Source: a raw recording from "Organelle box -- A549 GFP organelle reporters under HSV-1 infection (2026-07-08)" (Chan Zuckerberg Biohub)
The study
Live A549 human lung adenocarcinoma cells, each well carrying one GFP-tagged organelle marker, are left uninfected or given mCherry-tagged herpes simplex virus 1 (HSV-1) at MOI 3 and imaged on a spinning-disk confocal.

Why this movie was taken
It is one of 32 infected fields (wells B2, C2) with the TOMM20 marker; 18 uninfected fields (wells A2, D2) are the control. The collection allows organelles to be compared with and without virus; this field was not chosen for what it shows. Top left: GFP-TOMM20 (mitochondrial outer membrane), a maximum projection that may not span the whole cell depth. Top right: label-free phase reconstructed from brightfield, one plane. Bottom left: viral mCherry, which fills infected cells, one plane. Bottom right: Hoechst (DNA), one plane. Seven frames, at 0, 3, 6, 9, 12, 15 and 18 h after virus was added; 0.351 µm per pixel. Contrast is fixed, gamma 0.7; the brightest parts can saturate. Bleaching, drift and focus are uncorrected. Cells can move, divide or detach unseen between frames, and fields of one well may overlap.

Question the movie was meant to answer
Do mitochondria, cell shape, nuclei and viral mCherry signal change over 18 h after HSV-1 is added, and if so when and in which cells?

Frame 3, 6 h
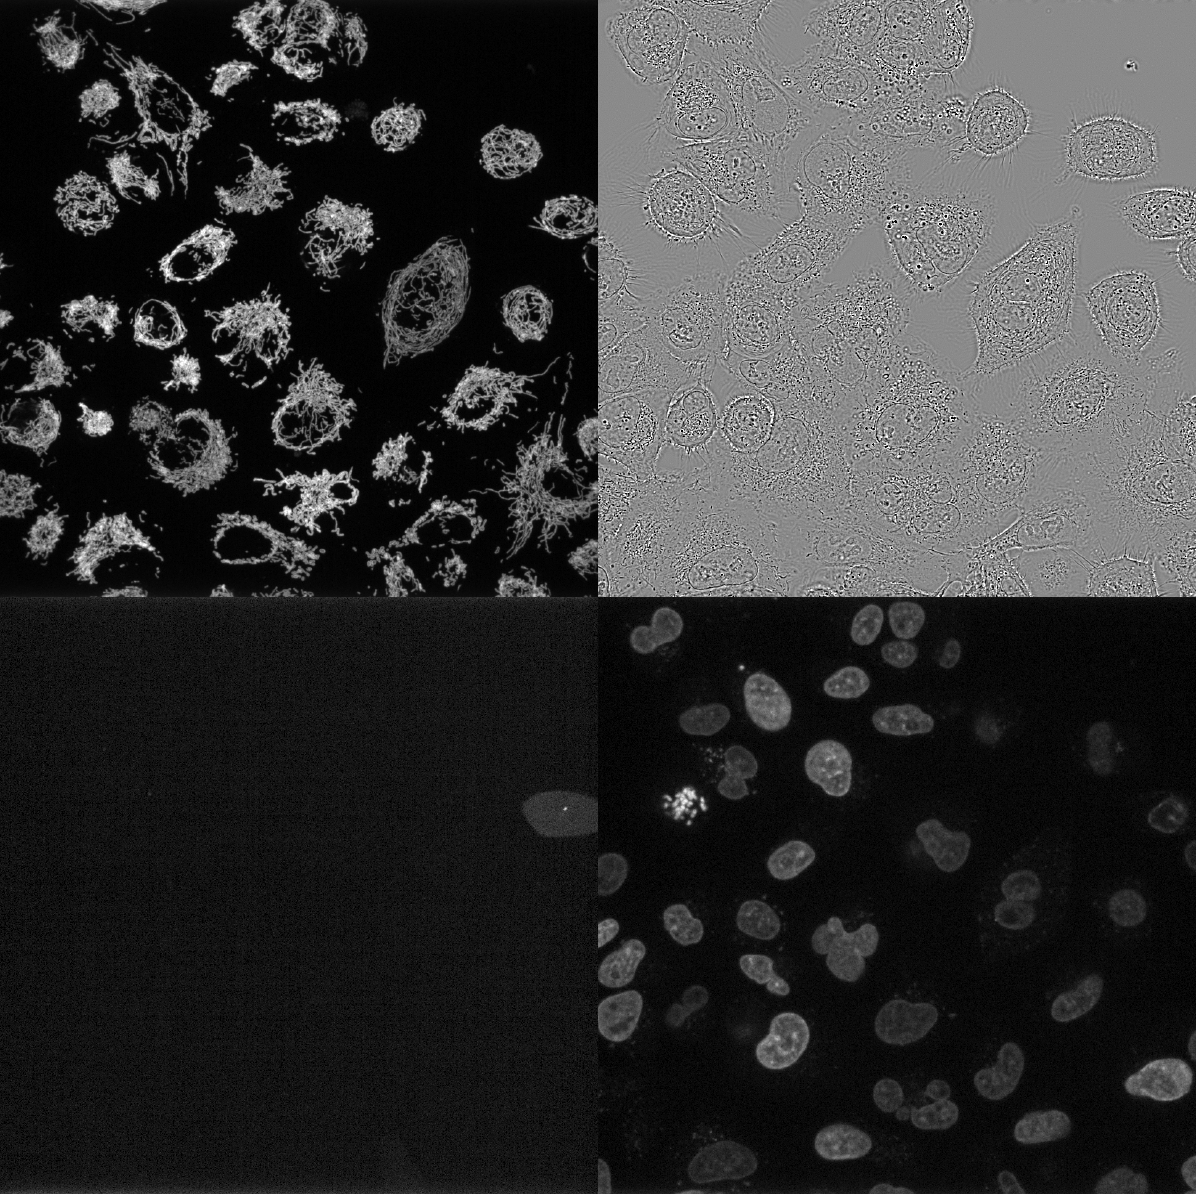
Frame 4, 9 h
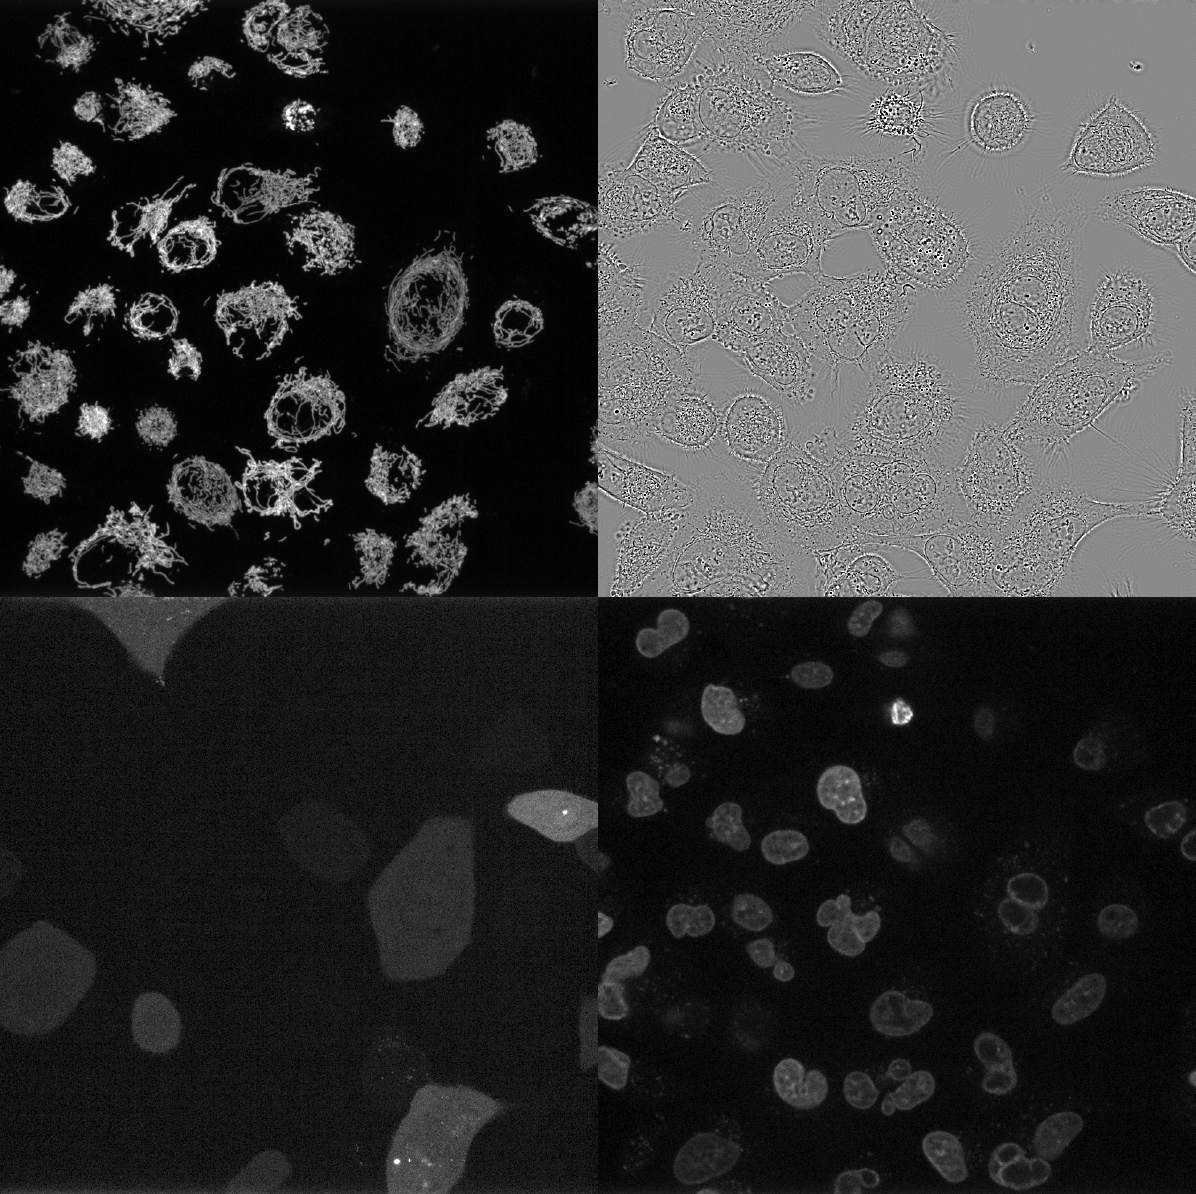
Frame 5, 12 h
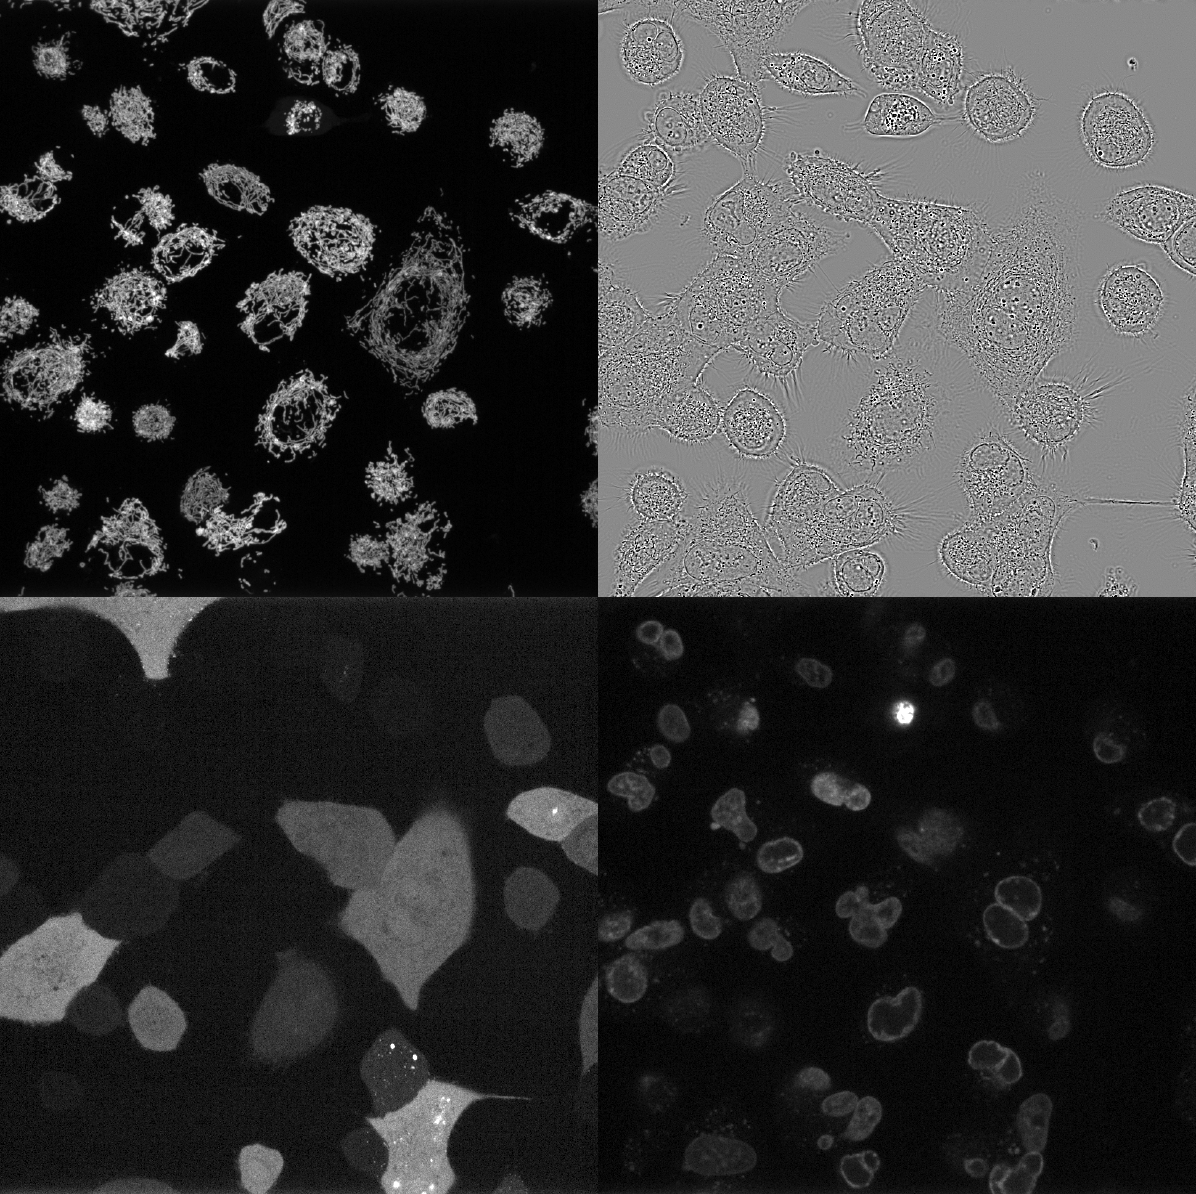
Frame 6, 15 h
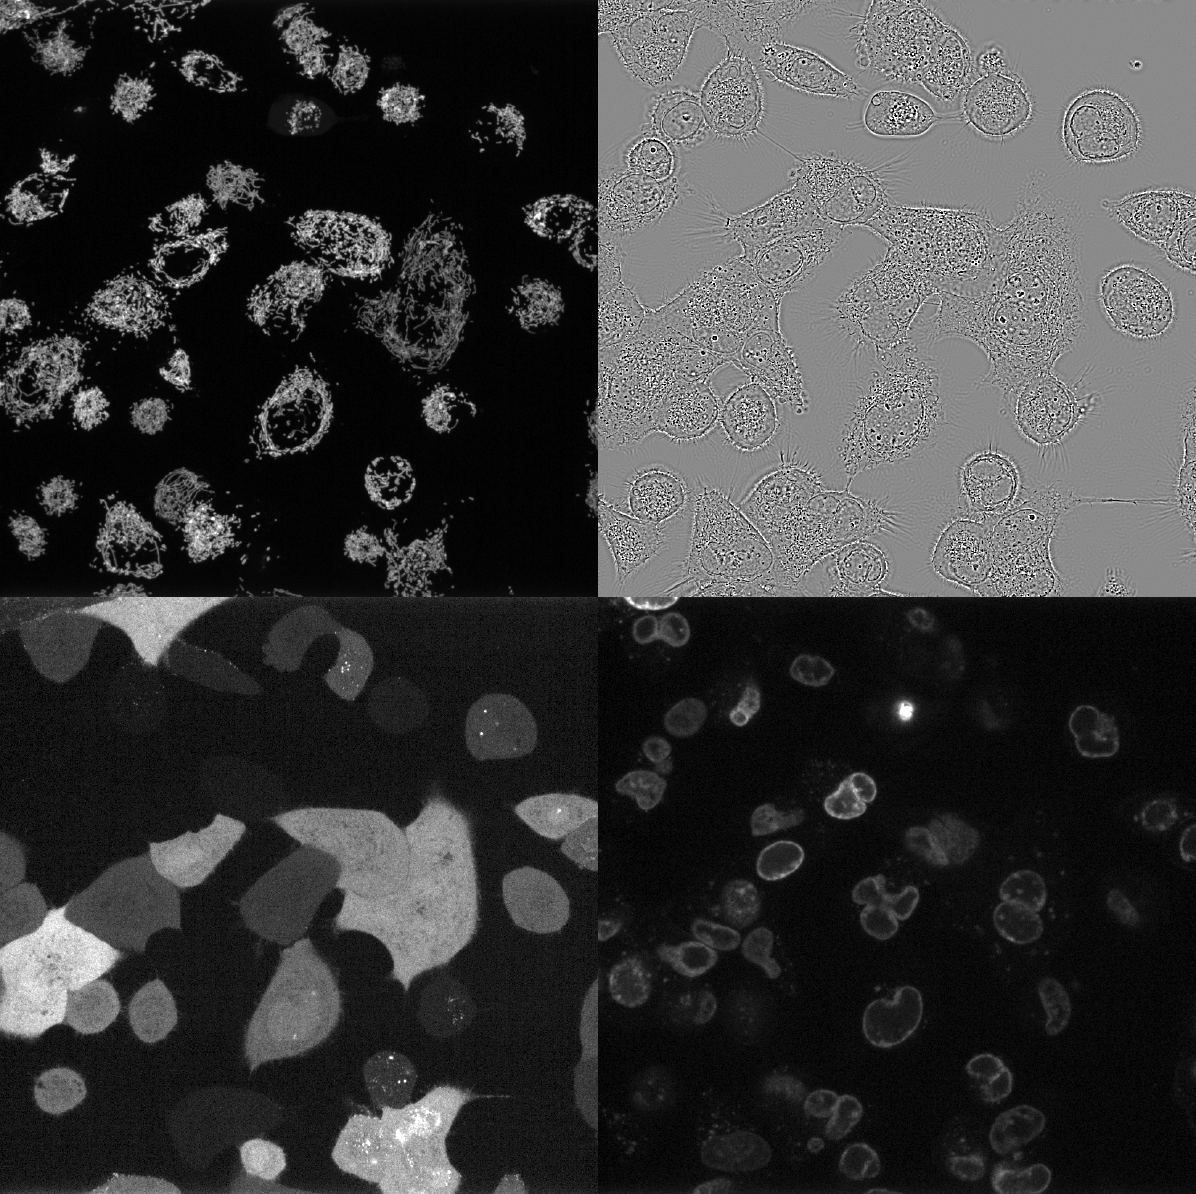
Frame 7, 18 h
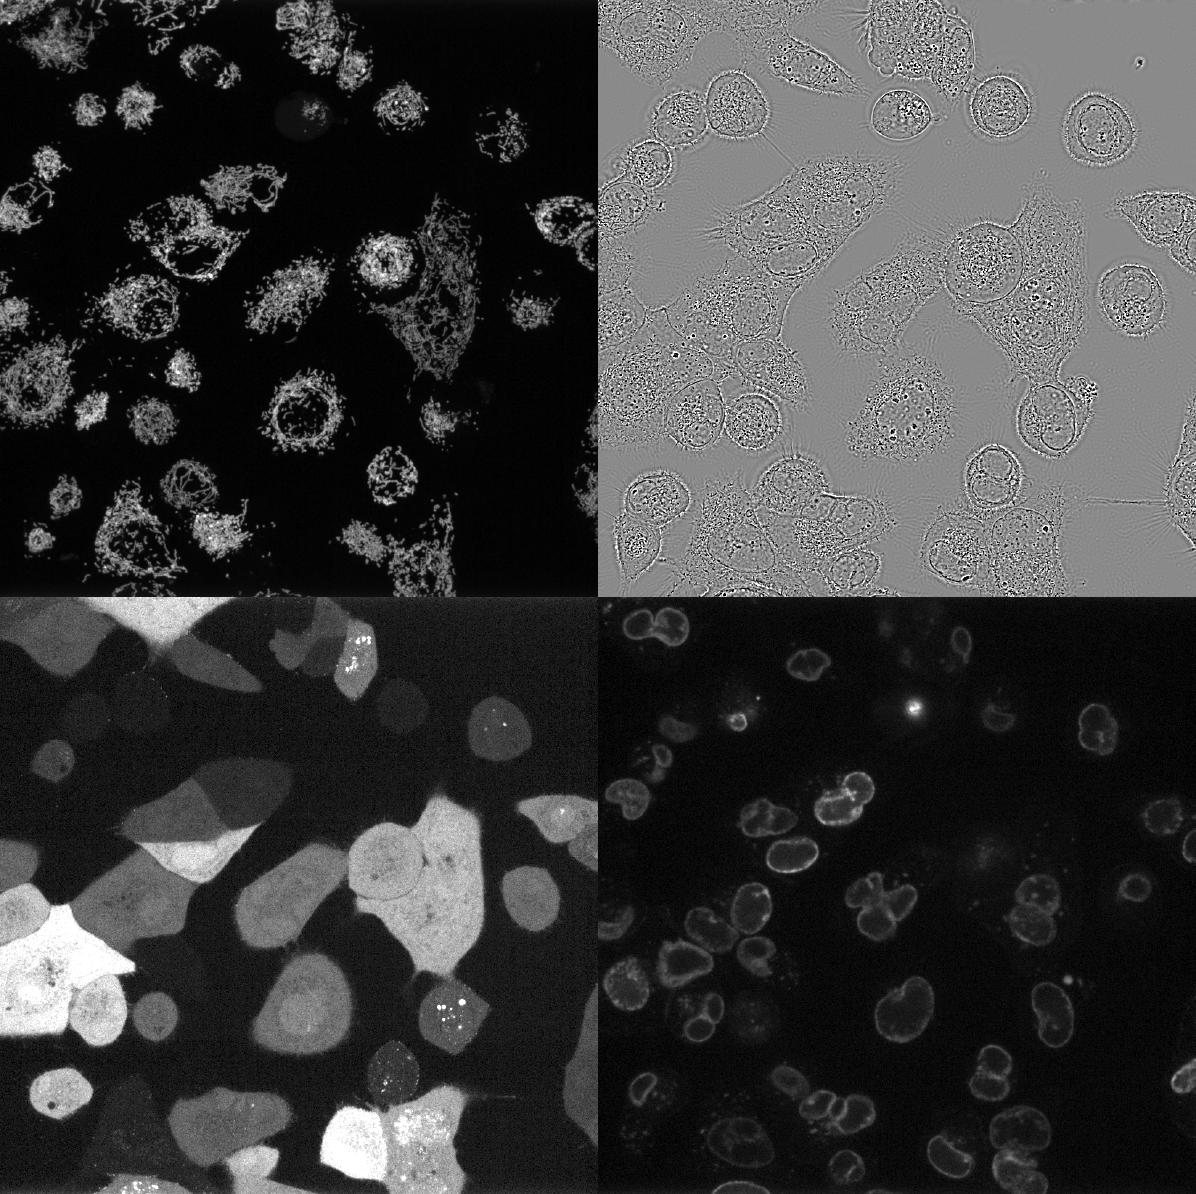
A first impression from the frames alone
Some of the brightest mCherry puncta sit in cells with a faint diffuse signal, and they grow coarser. Seen: dim cells contain a few very bright dots at 12-18 h; in one, several small dots at 15 h become fewer, brighter ones at 18 h. One such dim cell adjoins a strongly expressing cell. Known: mCherry resists lysosomal degradation. Inference: these cells may have taken up debris or vesicles from bright neighbours, may be degrading their own viral product by autophagy, or may hold growing aggregates. Puncta out of proportion to cytoplasmic reporter argue against simple overexpression, and sequestration would suggest a cell resisting infection.

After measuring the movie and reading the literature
Red viral dots sit over swollen infected nuclei
In herpes-infected lung cells that make little of the virus's red reporter, some hold very bright red dots; most of these dots lie over the cell's altered nucleus, as clusters of a tagged viral protein would, rather than being debris taken from neighbours or a sign that the cell is resisting.

Three things are untested and come first: no lysosome, autophagy or capsid marker was imaged, the fusion partner of the viral mCherry is not stated, and mCherry is one plane every 3 h. What the dots are is therefore inference.

The dots are real. Of cells with weak diffuse mCherry in four infected fields, 6/48, 12/48 and 10/53 cell-frames at 12, 15 and 18 h contain bright puncta. Two uninfected fields give one detection between them. They are not a property of dim cells: 6/33 vs 8/27, 11/34 vs 10/42 and 10/46 vs 15/55 of dimmer and brighter cells have them, with no significant difference at any threshold tried. They do look out of proportion in dim cells, which partly reflects a small denominator and a clipped display. Coarsening is clear in one of four cells followed; in two the dot signal falls, and one cannot be measured.

The reader's three suggestions were uptake, autophagy and growing aggregates. A test of where dots lie changed the answer. Of 245 puncta in 59 cell-frames, 168 are over the nucleus. In dim cells it is 66 of 91, against 46 for random points in the same cells, and 19 of 26 cell-frames have most dots there; sliding the dots away from the DNA image removes the excess. In overlays the dots lie inside hollow, rim-stained nuclei. Such nuclei mark infected cells: 11/15 measured nuclei of dotted dim cells exceed a rim index that only 14/176 uninfected nuclei reach. Against this, 77 dots are outside nuclei, one main-field cell has many outside at 18 h, and one field is not significant alone (12/26, p=0.057). Dots just above or below a nucleus could be miscounted.

Uptake from bright neighbours is not supported by any distance test to bright cells. Two observations lean towards it: edge dots at 9 h in two cells, and dotted dim cells lying nearer to each other at 18 h (p=0.015, one of several tests). Resistance is not supported: two cells plateau, others rise up to 4.8-fold, and slower growth of dotted cells is not significant in a very small sample.

The best explanation is nuclear foci of a virus-encoded mCherry product in infected cells. The nearest paper opened, PMC3432071, describes nuclear aggregates of fluorescent VP26 fusions, depending on tag, cell type and stage. Near-equal diffuse mCherry in nucleus and cytoplasm is a point against a pure capsid fusion. Lysosomal or aggregated free mCherry remains the main rival. The dataset has no paper. As a description this is a new setting for a known kind of behaviour; stating the construct would settle much of it.

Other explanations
1) Cell-autonomous lysosomal/autolysosomal mCherry or cytoplasmic aggregates, about 22%: fits the 77/245 non-nuclear dots and known mCherry behaviour; the nuclear enrichment speaks against it as the main class, unless perinuclear lysosomes lie above or below the nucleus. 
2) Uptake of debris, vesicles or particles from bright neighbours as the main source, about 8%. For: at 9 h, faint dots line the upper edge of A and lie near (357,553) over TOMM20-positive area without diffuse mCherry that is weakly positive by 12 h; at 18 h dim puncta+ cells lie closer to another puncta+ cell, 78 vs 165 px, p=0.015, one of several tests, not seen at 15 h (94 vs 136, p=0.51). Against: dim puncta+ vs puncta- distance to a bright cell, medians 28 vs 48, 26 vs 19, 10 vs 1 px (p 0.15, 0.98, 0.82), touching 2/6 vs 8/42, 4/12 vs 15/36, 5/10 vs 23/43; to cells bright 3 h earlier, p=0.48 and 0.27; specks in mCherry-negative areas no nearer to bright cells than chance (rank 0.48, 0.55, 0.47, n=22, 23, 73; 0.29 at 9 h, n=5). 
3) Sequestration that resists infection, about 5%. For: A and Q plateau (0.96-1.05-fold per 3 h) and fold growth is lower in puncta+ dim cells, 1.05, 2.0, 2.7 vs median 3.3 (p=0.09, n=3 vs 28), then 0.96-4.8 vs 2.55 (p=0.22, n=6 vs 28). Against: altered nuclei as above. Underpowered, not excluded. 
4) Noise, autofluorescence or hot pixels, about 1%: the same detector gives 1 and 0 detections at 6-18 h in two uninfected fields. The remaining ~4% is unassigned.

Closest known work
PMC3432071 (opened at passages): fluorescent fusions of HSV-1 capsid protein VP26 form nuclear aggregates that depend on tag, cell type and stage of infection; mRFP tag has the least tendency. Same: red dots in infected nuclei of a subset of cells. Different: Vero, HeLa, RPE and neurons are named in the passages read, fusion known, fixed/confocal and correlative EM; here A549, fusion unknown, live. PMC9278655 (opened at passages): mCherry aggregates in neurons, cites lysosomal accumulation; no virus. PMC13399571 (opened at passages): mCherry puncta with LC3B in HeLa and HepG2, and mCherry entry into nuclei; no virus. PMC3416809 (opened at passages): VP26 with LC3 in resistant gro29 mouse cells, not parental cells; nearest to the resistance idea. PMC6570482 (opened at passages): variable and abortive single-cell HSV-1 infection; no puncta in passages returned. PMC4482649 (opened at passages): HSV-1 with a free mCherry cassette; no puncta passage returned. PMC5742154, PMC11915793 (abstracts only): released particles. Left as new: the co-occurrence with low diffuse reporter in live A549 cells, as description only.

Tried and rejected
My first submission favoured lysosomes or aggregates and called the puncta mostly cytoplasmic by eye; the nuclear test contradicted that, and I changed it. The earlier sign was already in a check (within-cell Hoechst percentile of puncta 0.63-0.78). First spot detector marked cell edges and was replaced. Threshold 50 gave rho 0.48-0.70 with diffuse but counts noise in bright cells (noise 22-55); at >150 rho is 0.27 (p=0.017), 0.06, 0.07. GFP percentiles of a check include such noise. At >150, puncta do not favour high GFP-TOMM20 (0.28-0.49 by field), weak because GFP is a projection. Within the nucleus, puncta show no preference for bright or dark Hoechst (percentile 0.51). A check returned no output and was rerun as 27 and 28. The rim index did not separate dim puncta+ from puncta- cells (p 0.66-0.78). Segmentation merges some touching cells. The display could shape the finding: clipping hides puncta in bright cells and caps dot brightness, gamma was inverted, the single mCherry plane and 3 h gaps confound dot number and size with movement; no mCherry projection or averaging is involved.

